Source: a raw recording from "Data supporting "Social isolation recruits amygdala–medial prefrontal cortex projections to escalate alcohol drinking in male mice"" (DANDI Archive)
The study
The authors ask how social isolation and the pathway from the basolateral amygdala (BLA) to the medial prefrontal cortex affect alcohol drinking and neural responses to alcohol and social contact in male mice. Neurons were imaged before or during isolation, in drinking or resident-intruder tasks.

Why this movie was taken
It is one of many recordings, an excerpt of a cued 10% sucrose versus water session during social isolation. In this task a light signals about a minute of bottle access. Mouse Cohort13b-M3-1 moves freely; prelimbic cortex is imaged by one-photon head-mounted miniscope through a GRIN lens. GCaMP7f brightens when a neuron is active. Left: background-filtered fluorescence. Right: each pixel minus its 25th percentile in this clip (a difference, not dF/F). The clip has 200 frames over 59.7 s, about 0.3 s apart, each averaging 3 raw frames. Cue, lick and optogenetic stimulation times could not be aligned; in the prefrontal recordings BLA terminals were stimulated on some trials or days, so whether stimulation occurs here is unknown. Motion and bleaching were not corrected. Scale not recorded; the picture may be rotated or mirrored.

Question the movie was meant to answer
Does prelimbic activity change during a sucrose-water session in an isolated mouse, and when and where in the field?

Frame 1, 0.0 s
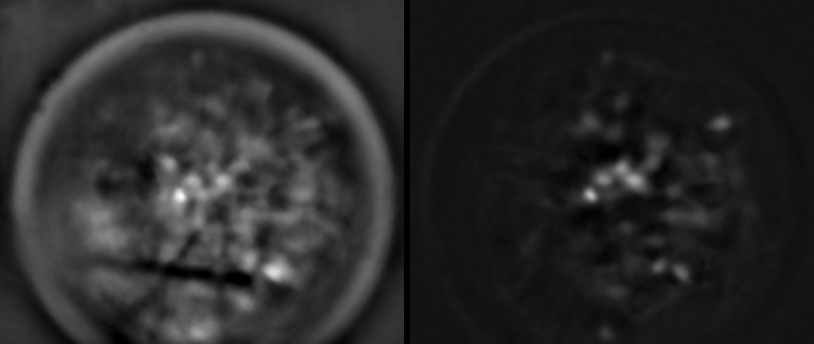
Prelimbic neurons here are already active in a sparse, uneven pattern. A cluster of about four bright, soma-sized spots near the middle of the field stands well above its own low level for this clip, with weaker activity in an isolated cell off to one side and a pair beside the large vessel. Most of the surrounding tissue is near its low level.

Prelimbic cortex contains excitatory pyramidal neurons, held in check by local interneurons. In mouse slices, glutamatergic BLA axons excite prelimbic pyramidal neurons and also recruit local inhibition [PMC4804386], so this input can excite cells directly or suppress them through feedforward inhibition. Spiking opens voltage-gated calcium channels; calcium binds GCaMP7f, which brightens quickly and fades as calcium is cleared, so each bright cell probably fired within the last few seconds or is still firing. Blood absorbs light, making the vessel and its branches dark landmarks.

The session asks whether an isolated mouse's prelimbic ensembles change around access to sucrose or water, but neither cue, lick nor stimulation can be assigned to this moment. The cluster may share input, or scattered out-of-focus light may make neighbours seem more alike. Some cells that look bright in the filtered view rise little in the difference view, so steady brightness alone does not indicate firing.

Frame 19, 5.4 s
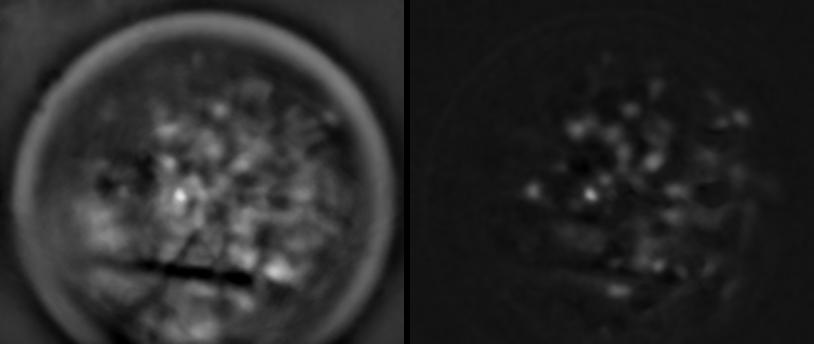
Prelimbic activity is passing from a concentrated central group to a more scattered set of neurons. Three of the four cluster cells fade over about 3.6 s, while the fourth, at the cluster's edge, dips and then rebounds to a peak near 3.0 s. Because these neighbours diverge, shared scattered light cannot account for all of the cluster's signal, and at least this cell has its own firing history. The fading is slow for GCaMP7f, whose signal halves in roughly 0.1 s after a visual stimulus in mouse visual cortex [PMC10060165]. Fades of seconds are usual for cells in this recording, so they could reflect slow calcium clearance as well as tapering firing.

Meanwhile a cell just beyond the cluster strengthens to about 3.6–4.5 s, a separate cell on the vessel-free flank switches on from about 2.7 s, and several others rise modestly. Such turnover could reflect changing inputs, spike-frequency adaptation or local inhibition. The staggered onsets argue against one abrupt, field-wide drive, but do not exclude BLA stimulation or a task event. The late, diffuse brightening beside the vessel may be tissue movement.

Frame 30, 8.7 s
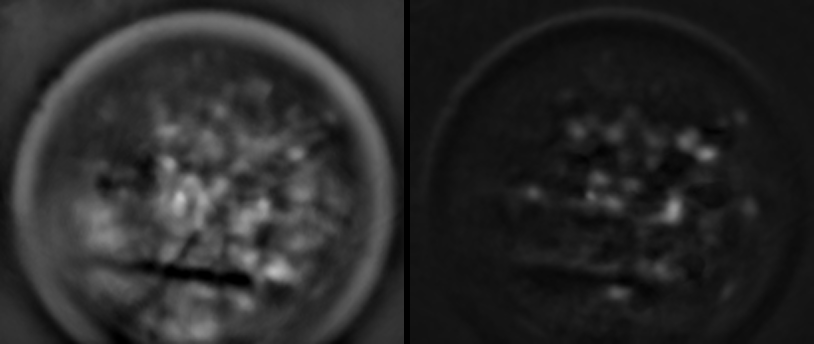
Activity in this patch of prelimbic cortex is changing hands again: some neurons quieten as others are recruited, with no field-wide surge. The small central cell that was brightest at 5.4 s declines in steps, while three close neighbours strengthen around 7.2-7.5 s, and one of them keeps its signal to 8.7 s. Farther from the vessel, two adjacent cells take turns: one brightens modestly by 6.0-6.6 s, its neighbour overtakes it by 7.2-8.1 s, then the first climbs again to its highest level. A separate site nearer the vessel builds from about 7.2 s into the strongest signal, probably through continued firing rather than one brief burst.

This staggered exchange fits shifting excitation and local inhibition, but neither the source nor any link to sucrose, water or stimulation can be identified. The lens rim and vessel edge appear in the difference view at 8.1-8.7 s, indicating movement, so weak late changes are unreliable. The two strongest gains also appear in the filtered view as compact spots, favouring real calcium rises. The strongest site's elongated shape could be a soma with a process, or overlapping cells.

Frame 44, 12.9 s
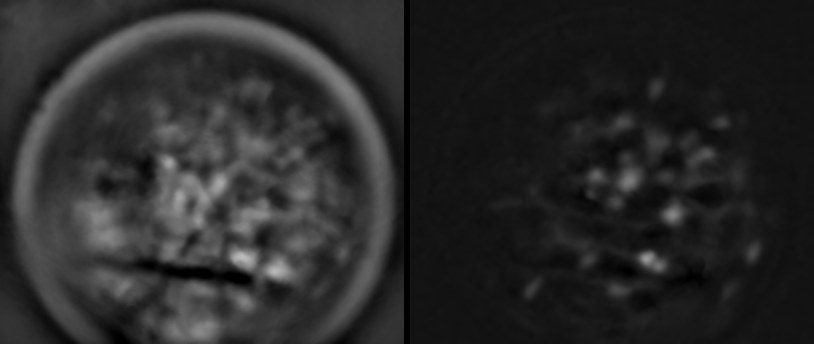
Prelimbic activity keeps rotating among neurons, now toward the vessel and the upper central group. The site that was strongest at 8.7 s peaks around 10.2 s, then loses about a third of its signal over the next 2.7 s. That pace is ordinary for this recording, so it shows that strong firing has ended or eased but not whether it tapered. The two adjacent cells farther from the vessel also weaken.

Beside the vessel, one neuron of a touching pair climbs from about 10.8 s and leads at 11.4 s; its partner overtakes it by 12.3-12.9 s. The filtered view brightens there too, favouring a real calcium rise. Centrally, one cell is modestly active at 10.2-10.8 s, then fades as a larger neighbour builds from 11.4 s. Such handoffs could reflect shifting excitation or local inhibition, with no sign of a synchronous field-wide drive.

The strongest site rounds up as it peaks, making overlapping cells or movement likelier than the soma with a process suggested earlier. Thin vessel-like lines at 12.3-12.9 s indicate renewed movement, so faint streaks near the periphery are uncertain.

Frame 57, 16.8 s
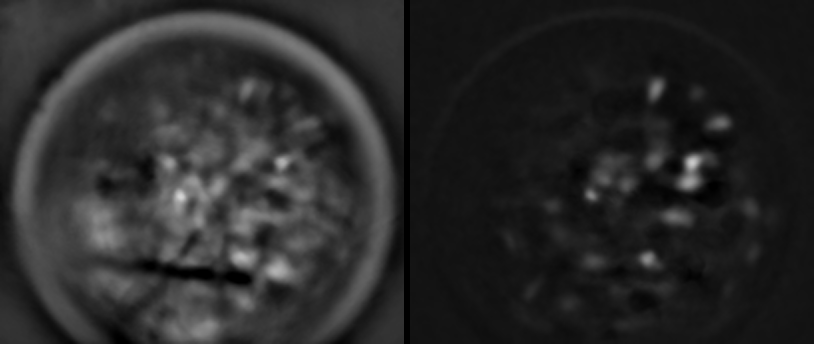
Prelimbic activity now gathers in neurons on the flank away from the central cluster, a more regional recruitment than the earlier one-for-one handoffs. A faint curved group there strengthens from 13.5 s; one compact cell within it dominates by 15.0 s, its neighbour on the vessel side rises with it, and both stay high through 16.8 s. A more peripheral cell builds from 13.5-14.1 s, and an elongated site farther from the vessel follows by 15.6 s. The two main cells climb for about 3 s, which implies continued firing, and the staggered onsets could reflect shared excitation reaching cells with different thresholds, though stimulation or a task event remains possible.

The large central neuron fades, while a small cell at the cluster's edge brightens by 15.0 s, peaks near 15.6 s and declines. Beside the vessel, one cell of the pair outlasts its partner, then dims. Compact spots in the filtered view support the main gains. Dark patches beside bright cells could come from background filtering, so they do not show inhibition. The earlier strongest site widens at 16.8 s, possibly overlapping cells or movement.

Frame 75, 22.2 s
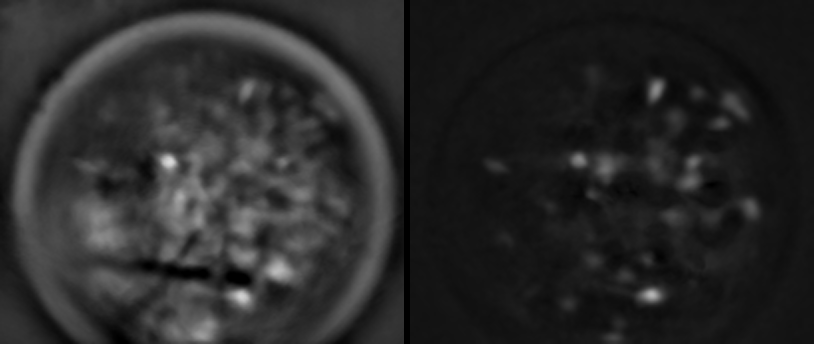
Prelimbic activity is redistributing again: the flank ensemble winds down while new neurons join at widely separated sites. The two dominant flank cells dim gradually together over about 5 s, losing roughly half their signal. Cells across this recording fade at about that rate, so the parallel decline need not mean shared input, inhibition or tapered firing; it fits two cells that stopped or slowed at similar times. In the central group, one site strengthens by 17.7-18.6 s and largely holds until 22.2 s, outlasting that usual fade and so implying continued firing.

Across the vessel from the fading beside-vessel pair, another cell stirs from about 18.3 s, pauses, then climbs steeply after 20 s to become the strongest by 22 s. A small cell at the central group's edge rises sharply after 21.3 s, more like a fresh burst. Both also brighten as compact spots in the filtered view. An isolated elongated site and a peripheral one appear more gradually. These staggered starts still give no sign of a field-wide surge, and no task event or stimulation can be assigned. A faint spot over a newly visible gap in the vessel could be calcium signal, blood flow or movement.

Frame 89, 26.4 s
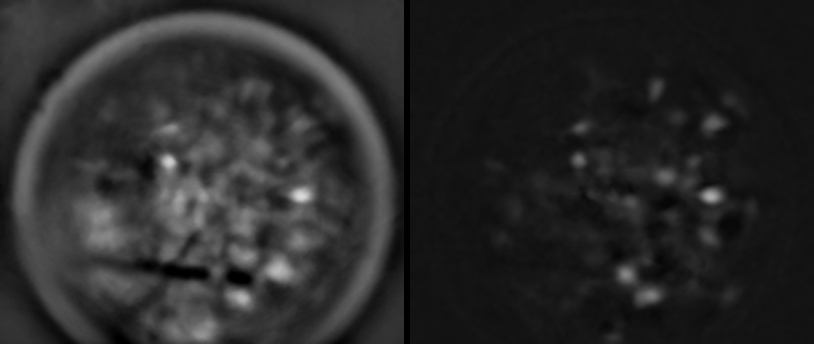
Prelimbic activity shifts to other neurons again, with two delayed, sustained recruitments. At the vessel gap, a rounded, soma-sized signal builds from about 22.5 s, peaks near 24.3 s and fades only slowly. This now favours a neuron overlying the vessel rather than blood flow or movement, though neither is excluded. On the far flank, a cell beside a slowly dimming pair appears by 23.7 s, climbs steeply after 24.3 s and becomes the strongest site at 25.8-26.4 s. Its compact brightening in the filtered view supports a real calcium rise, and its stepwise climb suggests repeated or accelerating firing.

The small central-group cell peaks near 22.8 s and loses about 40% of its signal by 26.4 s. That is the usual slow fade here, so a burst of a second or two around 22 s remains enough to explain it; its larger neighbour fades too. Another neuron between that group and the flank strengthens by 25.8 s, and a few scattered sites join by 26.4 s. Shifting excitation and inhibition could explain this turnover; the staggered starts again argue against a common abrupt drive.

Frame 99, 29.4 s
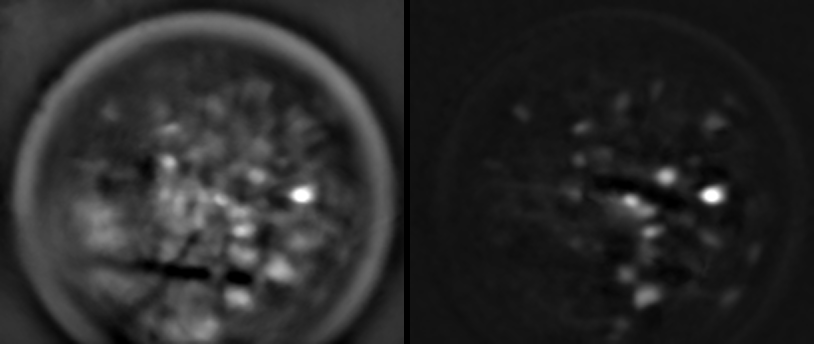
Prelimbic activity concentrates in a band running from the centre of the field to the far flank, the most regionally grouped recruitment since about 15 s. The far-flank neuron holds its level until about 27.3 s, then climbs again to its strongest signal by 28.5-29.4 s, implying accelerated firing. Its neighbour toward the centre peaks earlier, near 27.9 s, then eases.

Centrally, a diffuse glow builds from 27.0 s, and by 28.5-29.4 s an elongated, sharper signal emerges along its edge. Deeper cells or neuropil may have become active before in-focus neurons, though a focus shift could mimic this. A compact cell toward the vessel joins from about 28.5 s, while the vessel-gap neuron fades and the one across the vessel persists. Shared excitation with different thresholds could explain the staggered gains.

The dark band deepening between the bright sites could be filter undershoot, blood absorption or movement, so it is not evidence of inhibition. Neither a task event nor stimulation can be assigned.

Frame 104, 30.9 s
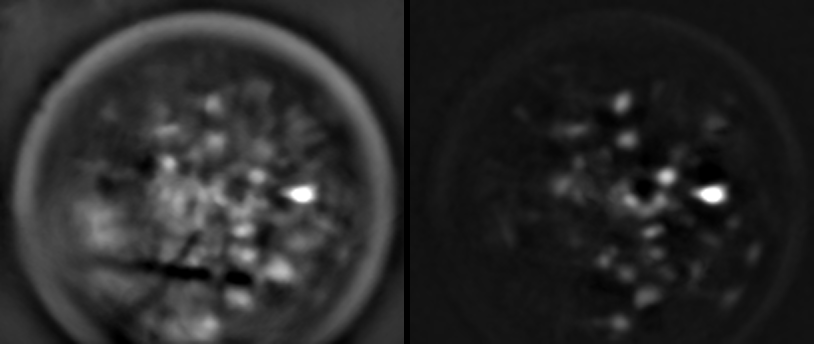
Prelimbic activity spreads out from the central band as many cells start to rise within about a second. The number of clearly bright sites goes from 13 at 30.0 s to 19 at 30.9 s, while the far-flank neuron remains the brightest. Its signal extends toward the centre into a pointed tip from about 30.3 s; this could be a process filling with calcium, an overlapping second cell or a small shift. Its neighbour toward the centre rises again to a peak near 30.3 s, then eases slightly, suggesting renewed firing rather than a simple decline.

Two neurons on the side away from the vessel join in sequence, the outer from about 29.7 s and the inner from 30.0 s. Both brighten as compact spots in the filtered view, favouring real calcium rises. From about 30.3 s a touching pair beside the vessel and a central cell start, and a fainter patch near the original cluster follows by 30.6-30.9 s, while the cell across the vessel dims.

The elongated central signal fades into a curved arc as the dark band shrinks to a soma-sized hollow. Active neuropil or several cells around a quiet spot could produce this, as could filtering or movement. So many starts at scattered sites fit a common input better than earlier handoffs did, though some cells decline and no cue, lick or stimulation can be assigned.

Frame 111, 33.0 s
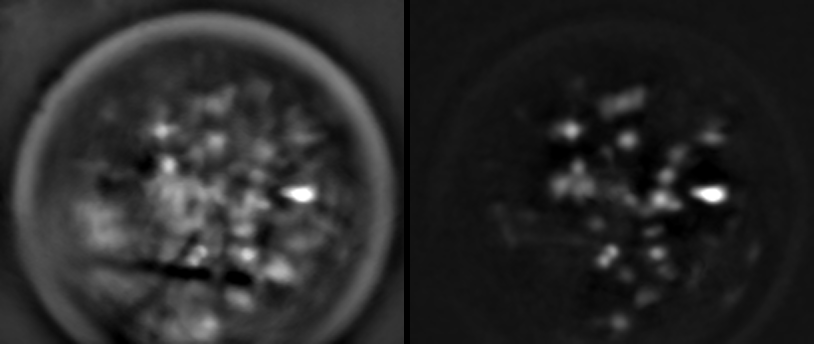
Prelimbic activity broadens into a multi-site pattern, completing the sharpest recruitment so far: clearly bright sites rise from 19 at 30.9 s to about 27 by 31.8 s, scattered on both sides of the centre, and then hold. The far-flank neuron peaks near 31.8 s and starts to ease. On the side away from the vessel, one cell climbs steadily to its highest level at 33.0 s. Beside the vessel, a touching pair brightens in step-like fashion: one partner, already rising before 30.9 s, steps up again near 31.8 s while the other climbs smoothly to match it by 33.0 s. This pair lies farther along the vessel than the one active near 12 s and was silent then. Both gains appear as compact spots in the filtered view, so calcium rises are likely. The pair may share input, but scattered light could exaggerate its similarity. The patch near the original cluster strengthens into several lobes, probably separate cells.

Such a grouped recruitment could reflect a common input reaching many cells, although the far-flank neuron's neighbour toward the centre dims over about 2 s meanwhile. The nearby corner of the arc sharpens into a two-lobed site. The hollow fades as surrounding signals weaken, favouring filter undershoot over a silenced cell. The outer cell of the earlier sequential pair dims and widens, perhaps as a neighbour joins. Faint vessel-like lines from 32.4 s show movement, so that widening is uncertain.

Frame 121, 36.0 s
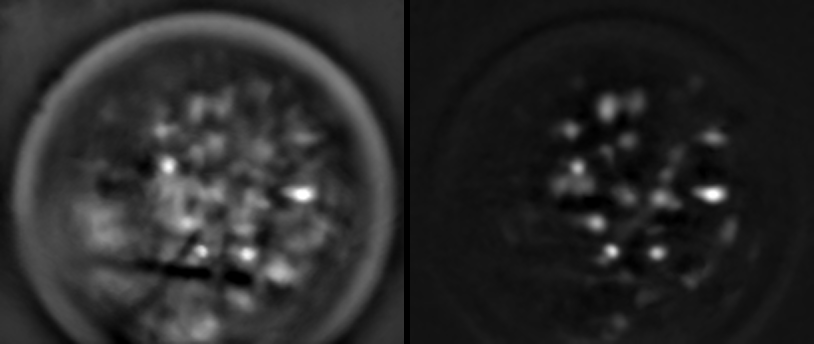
Prelimbic activity is narrowing to individual cells within groups that had been rising together, while the far-flank neuron, still prominent, fades by roughly a third from 33.0 to 36.0 s. The touching pair beside the vessel separates: one partner dims from about 33.9 s as the other holds, then brightens to 36.0 s, so scattered light cannot explain their whole signal and any shared drive was not lasting. The widened outer site resolves into two lobes by 34.5-35.1 s, one strengthening as the other fades, which now favours a second neuron over movement.

Between the original cluster and the vessel, a neuron builds from 33.6 s, peaks near 34.5-35.1 s and stays bright; a climb of more than a second implies repeated firing. A compact cell atop the patch near the original cluster also rises while the lobes below ease. Both gains appear in the filtered view.

The cell that peaked at 33.0 s wanes over 3 s, at the usual slow rate for this recording. Local inhibition, adaptation or shifting input could explain this sorting. Faint streaks near the flank edge and centre may be movement.

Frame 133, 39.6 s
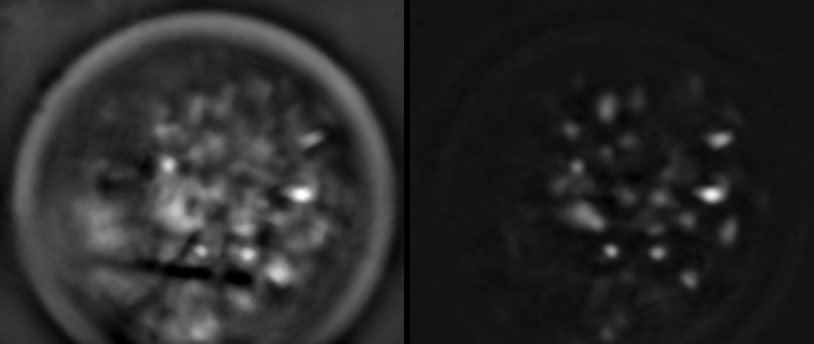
Prelimbic activity shifts from the centre toward the far flank and the area between the original cluster and the vessel. The far-flank neuron eases until about 38-39 s, then rebounds by 39.6 s, suggesting renewed firing. A hooked extension on it emerges from about 37.2 s and weakens as the soma rebounds, so an overlapping second cell is likelier than a process, though movement remains possible. Another flank neuron climbs to about 39.0 s and holds, while a more peripheral site also strengthens.

Between cluster and vessel, the compact neuron dims as an adjacent, broader signal grows from about 37.2 s and dominates by 39.6 s. This could be a larger or deeper neuron joining, or active neuropil. The filtered view supports this gain and the flank one.

A central cell peaks near 37.2 s, then fades, while the compact cells beside the vessel and atop the patch decline slowly, as cells here generally do once strong firing ends. This mix of gains and losses again fits shifting excitation and inhibition, without a field-wide surge.

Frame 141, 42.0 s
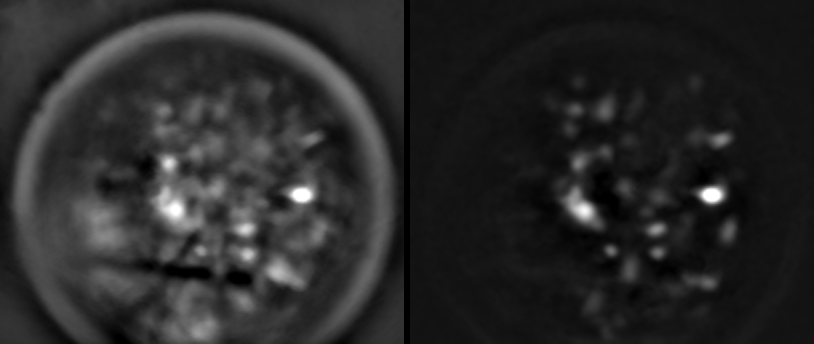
Prelimbic activity concentrates in two dominant sites while other neurons weaken around them. The far-flank neuron climbs steadily from 39.6 s to 42.0 s, extending its rebound and implying faster or renewed firing. The broad signal between the original cluster and the vessel also strengthens, and a compact core emerges within it by 41.7-42.0 s. The filtered view shows that core too, so an in-focus soma is now likelier than neuropil alone; the surrounding lobes are probably neighbouring cells or scattered light.

A cell between the centre and the vessel builds from 39.9 s to about 41.1 s, then holds. The vessel-gap site re-emerges by 40.5 s; its recurrence there further favours a neuron, though movement remains possible. Meanwhile the other flank neuron and the pair of compact cells beside the vessel dim. The two main sites rise together, which fits shared excitation, but coincidence is equally possible. The hollow deepening beside the growing site is probably filter undershoot, so it is not evidence of inhibition.

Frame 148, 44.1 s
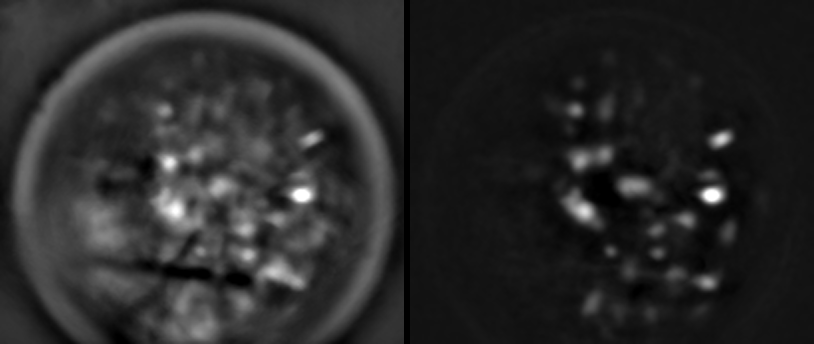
Prelimbic activity spreads from two dominant sites into a wider set of neurons, mostly after about 43 s. Centrally, an elongated signal emerges from 43.2 s and strengthens steeply to 44.1 s. Its faint two-lobed start suggests two adjoining cells, though one larger or deeper neuron is possible, and the filtered view supports a real calcium rise. Between it and the flank, a compact cell appears by 43.2 s, peaks near 43.5 s and eases slightly. Near the original cluster, two neighbouring cells strengthen, while a second flank neuron farther from the vessel climbs steadily from 42.6 s, probably the one that had been dimming.

The broad site between cluster and vessel and the far-flank neuron both peak near 42.3-42.6 s and then weaken together by roughly a sixth; the flank cell is bright enough to clip the display, which hides much of its loss. Matched rises and peaks in two cells far apart in the field strengthen the idea of shared excitation, because scattered light cannot link them, though one shared episode could still be coincidence. The vessel-gap site also fades.

The clustered onsets near 43 s could reflect a common input reaching some cells, but unchanged and declining neighbours argue against a field-wide drive; stimulation or a task event cannot be assigned.

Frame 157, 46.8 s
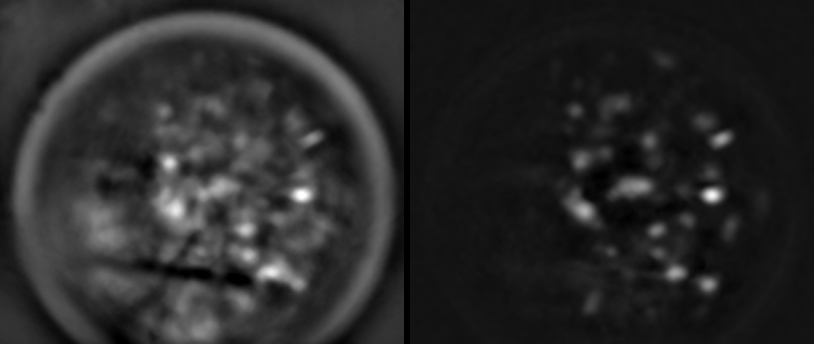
Prelimbic activity is winding down at its strongest sites while a few neurons continue or join. The far-flank neuron, its companion farther from the vessel, the broad site between cluster and vessel, and the two cells near the original cluster all dim gradually over about 2.7 s. That is no faster than the usual slow fade in this recording, so reduced firing is enough to explain it and no active suppression is needed; a small focus shift could contribute.

The central signal instead strengthens until about 45.6-45.9 s, then weakens and grows a tail toward the cluster by 46.8 s, perhaps an adjoining cell taking over. Beside the vessel, one neuron climbs from 44.4 s to about 45.6-46.2 s while its neighbour changes little. Vessel lines and the lens rim reveal movement near 45 s, but this gain persists as they fade and appears in the filtered view, favouring calcium. A dim cell near the second flank neuron appears by 45.6 s, and another beyond the central site emerges by 46.8 s. These mixed, staggered changes argue against a field-wide shutdown; no task event or stimulation can be assigned.

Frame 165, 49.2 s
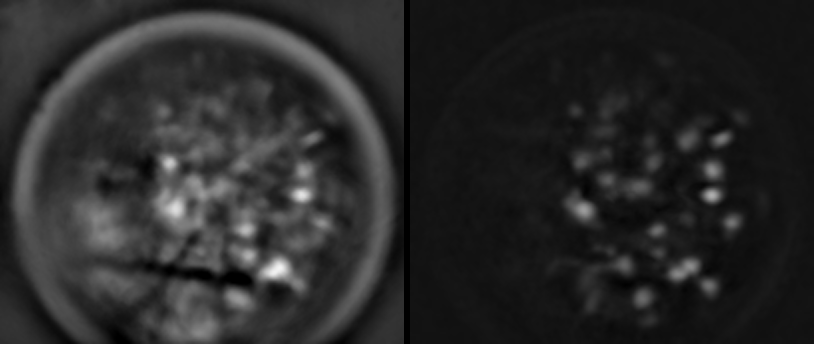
Prelimbic activity passes from its dominant cells to several weaker ones, extending recruitment around the vessel. The far-flank neuron dims throughout, while an adjacent cell strengthens from about 47.7 s to 49.2 s. Opposite trends in neighbours argue against a focus shift or scattered light alone. A peripheral flank cell becomes compact by 47.7 s and largely holds.

Beside the vessel, a partner appears against the active neuron from 48.0 s and overtakes it by about 49.2 s. Across the vessel, another neuron builds from 47.7 s. Both gains appear in the filtered view and outlast the movement seen at 47.1 s, favouring calcium rises. The vessel-gap site also returns from about 48.3 s, but vessel lines reappear nearby, so some of that gain may be movement.

Centrally, the elongated signal fades as a distinct lobe emerges toward the cluster by 48.9 s, supporting an adjoining cell. Shifting excitation or local inhibition could underlie these handoffs; the staggered starts again show no abrupt field-wide drive.

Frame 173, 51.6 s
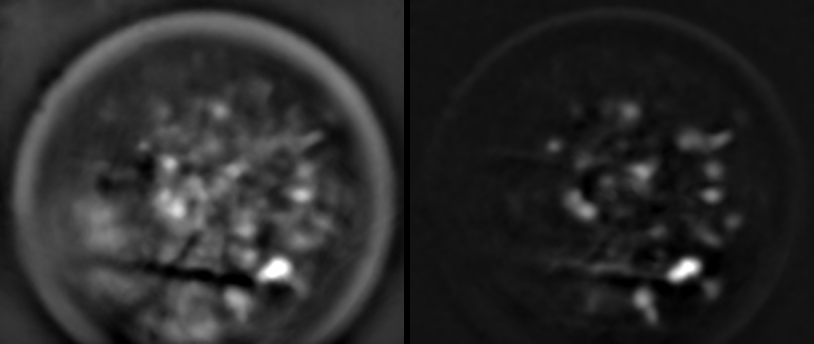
Prelimbic activity now concentrates in a touching pair beside the end of the vessel, one of the strongest surges so far. Both partners brighten together, with a steep rise between 49.5 and 50.1 s and a further climb until they nearly merge by 51.6 s. The filtered view brightens there as strongly, and the rise precedes the clearest movement, so accelerated firing is likely. These two cells are distinct from the touching pairs active near 12 s and 33 s, which lie farther along the vessel. After starting about 3 s apart, the partners may now share excitation, although scattered light could exaggerate their synchrony.

Centrally, the lobe toward the cluster peaks near 50.1-50.4 s and fades as a neighbour away from the vessel emerges and dominates by 51.3-51.6 s, another local handoff. A small cell at the periphery of the original cluster appears from 50.7 s, and a compact site farther from the vessel sharpens by 51.6 s, while two bright flank cells dim slowly. This selectivity argues against a field-wide drive.

The vessel-gap spot gives way to a vessel line and the lens rim reappears by 51.6 s, so late elongations, including the tail across the vessel, may be movement.

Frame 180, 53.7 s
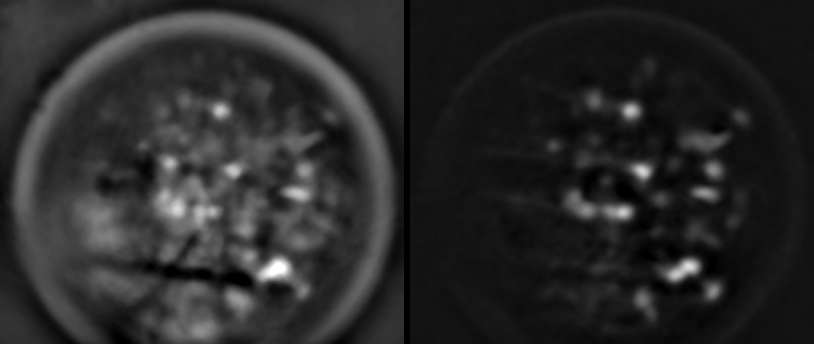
Prelimbic activity moves from the pair beside the vessel into a dispersed set of neurons. Both partners lose about a fifth of their signal over 2 s and separate into two lobes again, so their earlier near-merging probably reflected overlapping bright signals. Most cells here fade about this slowly, so the parallel decline fits the end of their surge without showing continued coupling.

Between the original cluster and the centre, a new signal starts faintly at 51.9 s, climbs quickly to about 53.1-53.4 s and then holds. A brighter core beside a dimmer lobe suggests two adjoining cells. The dominant central neuron sharpens and strengthens from 52.2 s, while the compact cell farther from the vessel climbs steadily and a weaker neighbour joins by 52.8-53.1 s. Against the far-flank neuron, a signal climbs to about 52.8 s while the neuron itself hardly changes, probably an adjoining cell. The filtered view supports these main gains, and they persist as the lens rim fades, favouring calcium over movement.

A cell past the pair also strengthens, while one across the vessel dims. Near-simultaneous gains could reflect common input, but these opposing changes argue against a field-wide drive.

